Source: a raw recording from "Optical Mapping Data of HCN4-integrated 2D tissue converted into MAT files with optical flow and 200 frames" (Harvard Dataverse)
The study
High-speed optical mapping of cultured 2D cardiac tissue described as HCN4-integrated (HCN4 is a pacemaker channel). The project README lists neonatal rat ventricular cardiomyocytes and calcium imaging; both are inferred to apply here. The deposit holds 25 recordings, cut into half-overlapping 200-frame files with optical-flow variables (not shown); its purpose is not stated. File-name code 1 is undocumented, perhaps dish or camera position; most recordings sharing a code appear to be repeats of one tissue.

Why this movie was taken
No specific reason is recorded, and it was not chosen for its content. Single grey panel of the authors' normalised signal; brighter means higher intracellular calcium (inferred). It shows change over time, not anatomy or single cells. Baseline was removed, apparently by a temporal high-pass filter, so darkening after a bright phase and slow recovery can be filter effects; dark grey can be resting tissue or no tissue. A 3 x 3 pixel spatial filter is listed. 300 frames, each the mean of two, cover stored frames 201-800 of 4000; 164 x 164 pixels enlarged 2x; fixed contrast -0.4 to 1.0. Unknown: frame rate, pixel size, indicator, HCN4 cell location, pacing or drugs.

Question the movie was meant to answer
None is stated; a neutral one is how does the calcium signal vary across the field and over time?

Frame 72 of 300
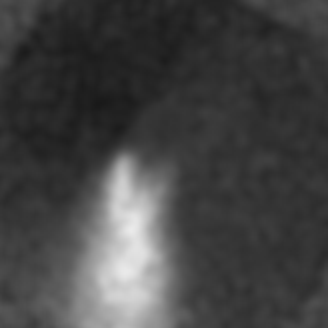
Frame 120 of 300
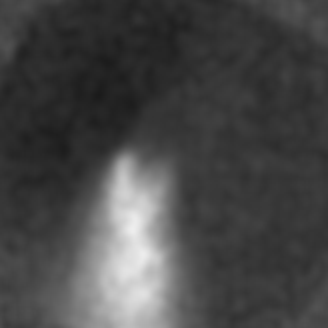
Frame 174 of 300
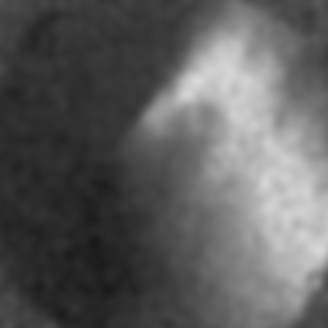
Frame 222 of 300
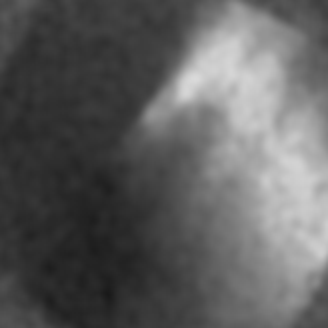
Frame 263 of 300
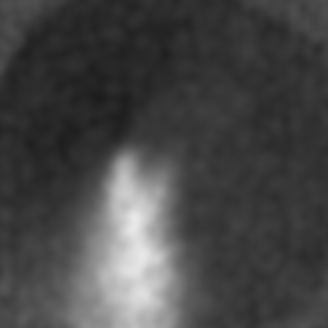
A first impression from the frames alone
A travelling step in the front seems to trace a second delay line roughly parallel to the core. In the frames, the leading flank carries a sharp step outside the forked tip (frames 26, 52, 77, 146, 171, 197, 265, 291, faintly 7 and 222). Compared by phase, the step is not at one fixed spot. It moves outward with the front, and its successive positions fall roughly on one slanted line, close to the slant of the core. The notes explain the notches only as patchy coupling. A step that keeps to a line on every turn suggests a long seam, with cells on one side firing later than those on the other. In aligned cardiac cultures, poor side-to-side coupling between strands can do this. The seam is inference: the positions were judged by eye, and a travelling kink from front curvature could look similar.

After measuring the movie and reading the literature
Wavefront notch mostly keeps to a tissue line
In one heart-cell sheet, a notch in a rotating calcium wave follows the same slanted line on every turn and in two of three other recordings of that sheet, though only one of those clearly shows that the line belongs to the tissue and its cause is unknown.

The sheet carries one spiral calcium wave turning every 23.8 frames around a slit-shaped core. Its leading edge carries a notch, and the reader asked whether the notch traces a seam in the tissue.

The notch is real in 1225. Averaging about 13 beats gives timing good to 0.05 frame. In that map the notch is a concave line, straight to 1.5 px, near the slant of the core and of the fast direction of conduction. Four of four beat subsets and three of three thresholds place it identically. Averaging and filtering are unlikely sources: it is visible in single frames. The 600-frame excerpts leave long-term drift unknown.

Is it fixed in the tissue? The needed test is the same dish with the core elsewhere. Three other recordings were opened. In 1233 the core lies 15.5 px farther across the fast axis but the line moves only 1-2 px, which is clear support. In 1221 the notch is present but 5 px inward, while the core moved only 4 px; support is weaker. In 1217, where the core moved farthest, the notch is nearly absent and only the convex partner remains, possibly as the spiral's own nose. So one of three recordings is decisive, one leans the same way, and one does not support it. All come from one dish. A uniform anisotropic model with the same outline shows no such concave line for either core position tried, so rotation and anisotropy alone do not easily explain it.

The delay-seam reading is weaker. Isochrones are not crowded at the notch; the front changes direction there, from crossing the fast axis to running along it. A slower belt lies about 10 px on the core side, but it moves up to 10 px between recordings, exceeds chance only in 1225, and is no slower than ordinary sideways spread in this sheet. In 1217 the wave crosses the line in the opposite sense without a notch, though too near the core to settle the matter.

The cause is untested. I first favoured a strip along which the wave runs ahead. Placed in the model, a fast strip, a slow belt and weakly coupled lines each gave almost no notch. The model spiral is wound more tightly, so these structures are not excluded, but none is supported. Nothing here shows cells, junctions or fibroblasts.

Ragged fronts and zig-zag sideways spread in aligned neonatal rat ventricular layers are known (PMC5554264). What remains new is small: one notch line staying near one site as the core moves, in one dish. Pacing from opposite sides, then staining along the line, would test it. The dataset record says nothing about it.

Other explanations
1. Kink tied to the rotating core: about 15%. For: parallel to core; 1217's right-half curvature matches 1225 better when shifted by its core offset (r 0.40 vs 0.28); absent notch in 1217. Against: 1233 fails it; uniform model gives none. 
2. Discrete seam delaying every crossing, as first proposed: about 15%. For: slower belt beside the line in 3 recordings; 1217's own core slit lies on the candidate segment. Against: no crowding at the step; belt moves up to 10 px between recordings and exceeds chance only in 1225 (1.2%; 27% and 26% in 1233 and 1221); its slowness is ordinary for sideways spread; 1217 crosses the other way (normal slowness -0.13) without a step, but beside its core, so confounded; model lines gave almost nothing. 
3. Functional refractoriness from the previous turn: about 8%. Notch depth does not follow period (about -0.20, -0.16, -0.14 at 23.2, 23.8, 27.3 frames, but -0.03 in 1217 at 27.3). Not directly tested. 
4. Processing artefact: about 2%. Same at three thresholds; visible in single frames. 
These alternatives partly overlap with the kept claim (a seam is also tissue-fixed).

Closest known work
Nearest: PMC5554264 (opened at search-word passages): neonatal rat ventricular layers on aligned nanofibres, optical maps plus simulation; velocity ratio 1.4-2.6 and zig-zag sideways propagation with locally misdirected fronts. Same: cell type (inferred here), anisotropy (2.6 here), ragged fronts. Differs: stimulated waves; no line followed across spiral positions in the passages read. Left as new: only that one notch line stays near the same tissue site in 1233 and 1221. 
PMC6131618 (opened at passages): simulated parallel atrial strands with sparse side links; sideways delay then fast lengthwise firing. A possible mechanism, not shown here. 
PMC6062105 (opened at passages): micro-obstacles in Ex293 monolayers; branching slows and front merging speeds conduction. Different cells and regular obstacles. 
PMC6195347, PMC6506689: search openings only.

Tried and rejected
Raw-frame edge-jump tracking was too noisy mid-turn (IQR up to 31 px). Row-wise ridge search was captured by the core in upper rows, so its 75-deg angle was discarded. Texture correlation split by travel direction falls to 0.05-0.16 for most opposed samples (0.45 in one, n 327; also 0.23-0.34 in two small 90-150 deg samples), so two-way delay is not shown. A longer-wavelength model did not sustain rotation in any of 4 runs. Structural model variants failed to give a strong notch.

